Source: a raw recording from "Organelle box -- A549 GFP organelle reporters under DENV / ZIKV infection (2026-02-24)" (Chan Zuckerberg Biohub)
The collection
Live A549 human lung adenocarcinoma cells, each well carrying one GFP-tagged organelle marker, were imaged in 3D every 6 h on a spinning-disk confocal, in two uninfected replicate wells, one dengue-infected and one Zika-infected well per marker. It lets an organelle marker be compared across these conditions over time.

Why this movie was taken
It is one of 17 uninfected control fields for the RAB11A marker, from well A5. Left: GFP-tagged RAB11A, a marker for recycling endosomes, as the archive's maximum projection, which may not span the cells' whole depth. Right: label-free phase of the same field, one plane, reconstructed from brightfield. There are only 4 frames, at 0, 6, 12 and 18 h after the first; 0.352 µm per pixel. Cells can move, divide or detach unseen between frames. Fluorescence is reduced in size and shown with gamma 0.7 and fixed contrast; the brightest parts can saturate. Bleaching, drift and focus are not corrected. The virtual-stain nucleus and membrane channels are not shown. Fields of one well may overlap and are not independent replicates. The field was not chosen for what it shows and may be uneventful.

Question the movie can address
Without virus, what do the RAB11A signal and the cells look like at each time point, and what, if anything, differs between them?

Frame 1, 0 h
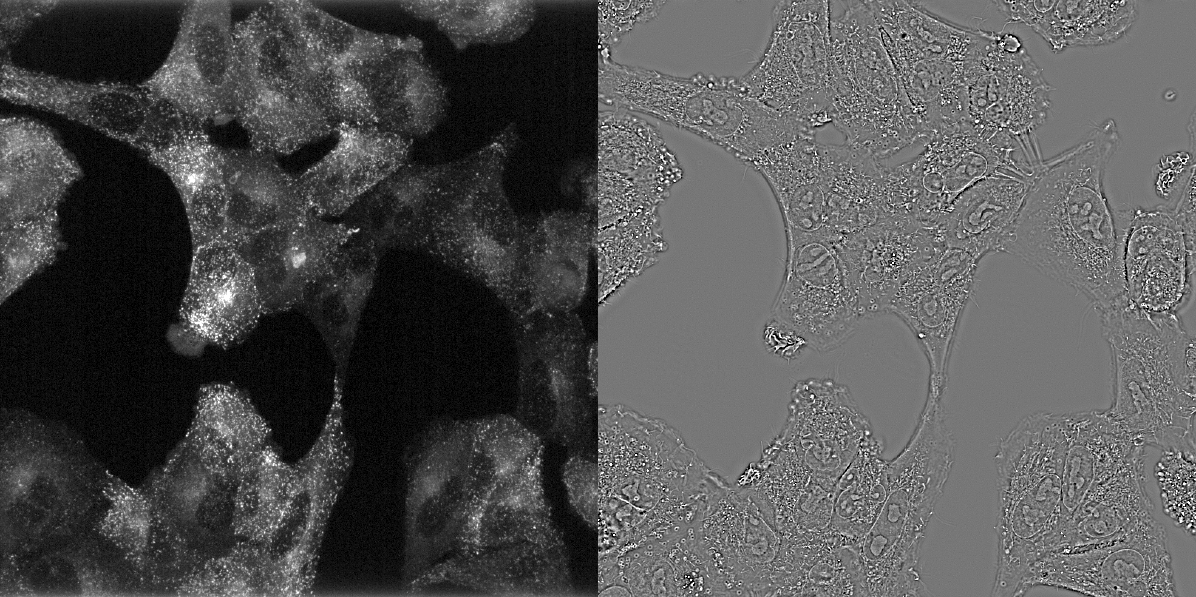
These A549 lung epithelial cells are running a recycling system that returns internalized receptors and membrane to the cell surface. RAB11A is a small GTPase that, in its GTP-bound form, sits on recycling endosomes and recruits effectors and motors. In other cells, these endosomes often gather around the centrosome and send carriers outward along microtubules and actin, while inactive RAB11A is held in the cytosol by GDI. This virus-free well gives the baseline against which dengue- or Zika-related changes can be judged.

At 0 h the cells form spread, subconfluent islands, some joined by thin extensions, and most nuclei show nucleoli in phase, as expected in interphase. GFP-RAB11A labels many separate puncta out to the cell margins, over a diffuse haze that is probably cytosolic protein plus unresolved vesicles. In the close-up, one cell at the island's edge also has a dense central cluster, probably its pericentrosomal recycling compartment. Its neighbours range from a compact bright patch to dim, sparse puncta, so marker level and endosome arrangement already differ between cells without virus. The small rounded body beside the bright cell has diffuse signal, few puncta and a coarse phase texture; it may be a dying cell or fragment. Puncta over nuclei probably lie above or below them in the projection.

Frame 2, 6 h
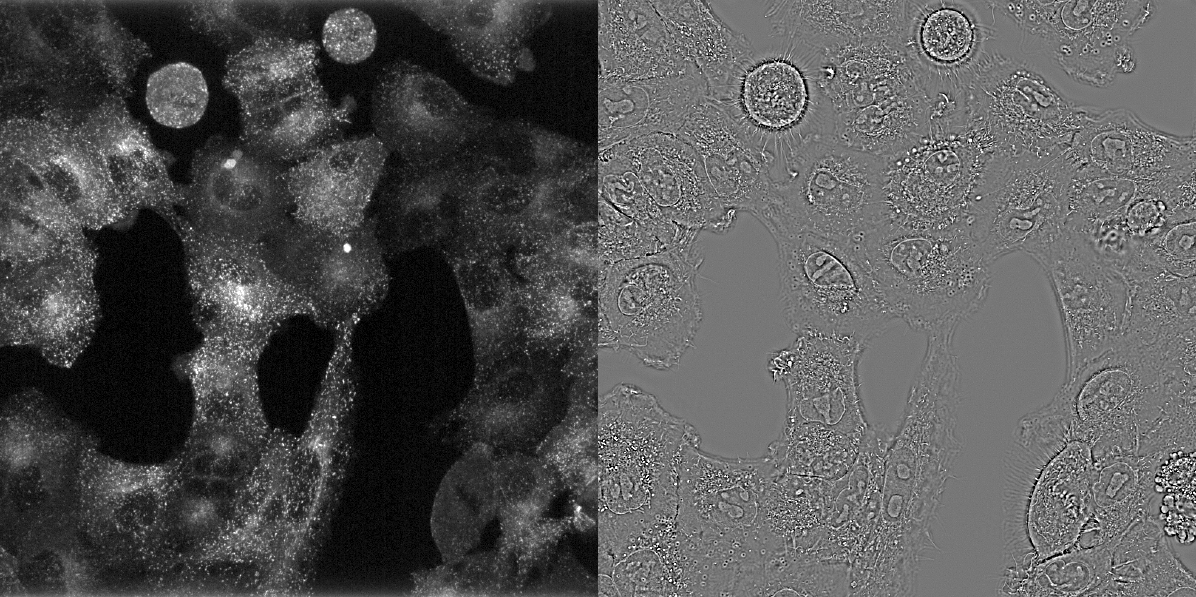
Without virus, the cells keep spreading and dividing, reorganizing their recycling compartments as they do. Two cells are now nearly spherical and tethered by radial retraction fibres in phase, and a third, dim cell is drawn into a dome with similar fibres. The dome gives the best evidence for mitosis: it shows no nuclear outline, and a phase-dense bar about 11 µm long coincides with a band where RAB11A signal is roughly 60% lower, as expected if a metaphase plate seen edge-on excludes cytosol and endosomes. One sphere has a fainter band of this kind, so both spheres are probably mitotic too, though no DNA marker confirms it. In all three, RAB11A is haze with fine puncta and no central cluster. In other cells, RAB11 endosomes can collect at spindle poles, but none is evident here. Rounding also thickens a cell, so a brighter projection need not mean more marker.

Cells have closed part of the space between the middle and lower islands, and bare substrate falls from about 35% to 24% of the field. A probable match to the bright island-edge cell, with the same folded nucleus, keeps its central RAB11A cluster where this bridge begins. Two dim cells contain compact, very bright bodies about 3 µm wide. These could be condensed endosomes or GFP aggregates, so such bodies are not specific to infection.

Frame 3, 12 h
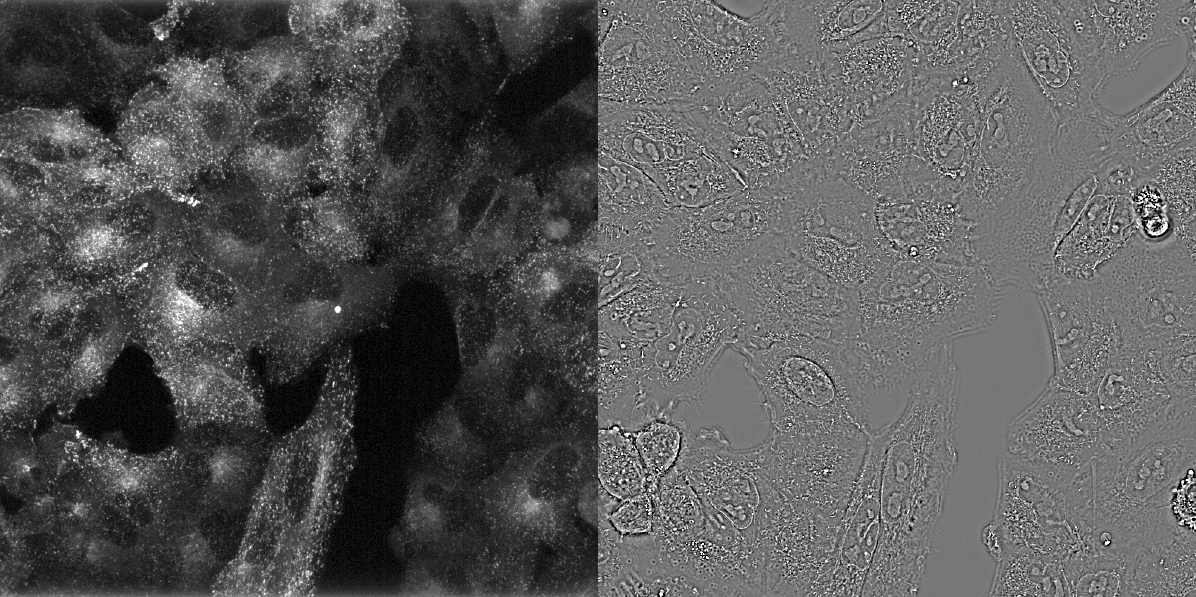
Over these 6 h the virus-free cells close most of the bare space between islands, from about 24% to 10% of the field, and both spheres and the dome with the chromosome-like bar are gone, replaced by flat neighbours with nucleoli. Their exit from mitosis and re-spreading would explain this, but the divisions fell between frames, so detachment remains possible and daughters cannot be assigned. A knot of small, sharply rimmed cells at one margin shows that not every cell is flat.

Many flattened cells show a hazy RAB11A concentration beside the nucleus plus puncta out to their margins, fitting interphase recycling compartments. The probable match to the bright island-edge cell still has its juxtanuclear cluster, so this arrangement can persist while its neighbours migrate. In the elongated cell beside the remaining gap, puncta align with its long axis, perhaps along microtubules.

Short, intense RAB11A clumps stand out at several borders. Two lie on ground that was bare 6 h ago, the others within a few micrometres of a present or recent gap edge. A smaller border clump was already present at 0 h. They may be endosomes gathered in protrusions, or midbody remnants, since RAB11 vesicles enter the midbody late in division [PMC3310825]. One compact bright body persists in its dim cell, slightly smaller than before, favouring a lasting condensate over a passing carrier cluster. A few small, coarse phase-dense bodies are probably dying cells, so some loss is also normal here.

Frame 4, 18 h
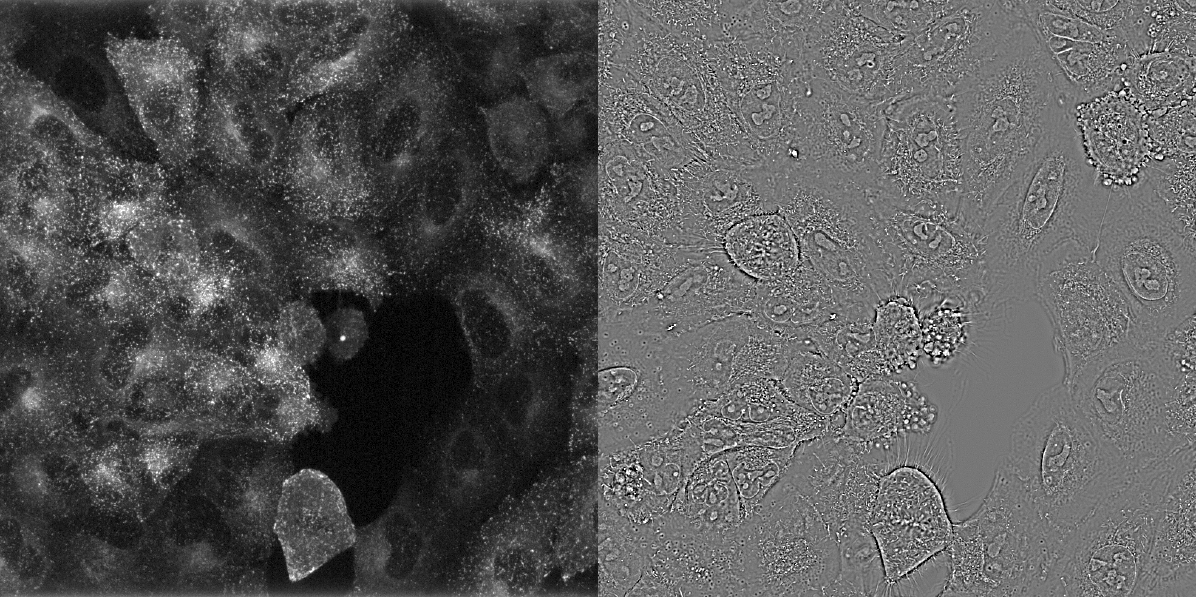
The virus-free sheet seals three of its remaining gaps, yet the main opening persists and shifts, changing from about 2,560 to 2,930 µm² as cells along it contract or round. The elongated cell that lined it is gone; a bright, dome-shaped cell with a sharp rim and long retraction fibres over bare substrate now sits there, and may be the same cell contracted. It lacks a nuclear outline and has a phase-dense row across its middle, which suggests condensed chromosomes and so mitosis more than simple loss of adhesion, although RAB11A shows no clear matching gap.

The dim cell with the compact RAB11A body has probably rounded too: that body now lies in a small sphere at the gap, beside another. Its survival over 12 h and this shape change favours a condensate or aggregate, but its bright area keeps shrinking, to under 2 µm, so it may be slowly dissolving unless bleaching or focus explains this. The pair could be new daughters, but their blebs and unequal haze also fit dying neighbours. A blebbing cell on the gap edge keeps puncta in its body, while its blebs hold mainly diffuse signal, as if cytosol entered with few endosomes. Deeper in the sheet, another cell is ringed by blebs and has dim haze with few puncta.

Flat cells keep juxtanuclear RAB11A clusters, whereas one rounding cell has scattered puncta, no visible nucleoli and a coarse central mass, probably entering or in mitosis. The earlier border clumps are no longer evident, so they were probably transient. Rounding, blebbing and uneven RAB11A therefore occur without infection.

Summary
RAB11A works on recycling endosomes, which return internalized receptors and membrane to the cell surface. At 0 h these A549 cells formed separate, spread islands. Their endosomes were scattered puncta over diffuse haze, and some cells also had a dense juxtanuclear cluster, probably around the centrosome. By 6 h cells had bridged some gaps, and two spheres and one dome, tethered by retraction fibres, held fine puncta in haze without a cluster. The dome also had a RAB11A-poor, phase-dense bar that fits a metaphase plate. By 12 h flat cells occupied their places and most bare space was covered. Many cells had juxtanuclear concentrations, an elongated gap-edge cell had puncta along its long axis, and short bright clumps lay at several borders. By 18 h the sheet had sealed its smaller gaps, but one opening persisted, lined partly by contracted, rounded or blebbing cells. Migration and probable division fit the filling of the field, although no division was caught being completed, and endosome arrangement broadly followed cell shape.

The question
The movie answers it partly. All four frames show uninfected cells with RAB11A puncta over haze, varying from bright, clustered cells to dim, sparse neighbours. The clearest change is growing cell coverage: bare substrate falls from about 35% to 24%, 10% and 7% of the field, and it also shrinks in two other uninfected fields. RAB11A brightness over covered area stays nearly flat, and bright local concentrations per covered area do not rise, so neither more RAB11A nor more clustering is shown. Rounding is clearest at 6 and 18 h, and border clumps at 12 h. A looser bright patch lies in a dim cell at 0 h, and compact bright bodies are seen from 6 h. One field without infected cells cannot reveal a viral effect.

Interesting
1. A compact RAB11A body probably stayed with one dim cell from 6 to 18 h, even as that cell rounded, while shrinking from about 2.8 to 1.7 µm. It could be a GFP aggregate or condensed endosomes, perhaps slowly dissolving. Persistence is fairly likely; identity is uncertain, and bleaching or focus could mimic the shrinkage. Photobleaching recovery, plus staining for endogenous RAB11A and transferrin uptake, would separate these.

2. Intense clumps lay at cell borders at 12 h, on or near recently closed ground or gap edges, and were not evident at those sites at 18 h. They might be recycling endosomes delivering membrane or adhesion proteins to new contacts, or midbody remnants; RAB11 vesicles do enter the midbody in other cells [PMC3310825]. Confidence is low. Imaging every few minutes with E-cadherin and midbody markers, then blocking RAB11A, would test this.

3. Rounded cells lacked the central cluster at 6 h, and one had a bar that RAB11A avoided; the blebs at 18 h held haze but few puncta. Dispersal may accompany mitosis, while blebs may admit cytosol with few endosomes. Confidence is moderate for the patterns and for mitosis in the cell with the bar, low for the other causes. Fast 3D imaging with DNA, tubulin and caspase reporters would distinguish division from death.

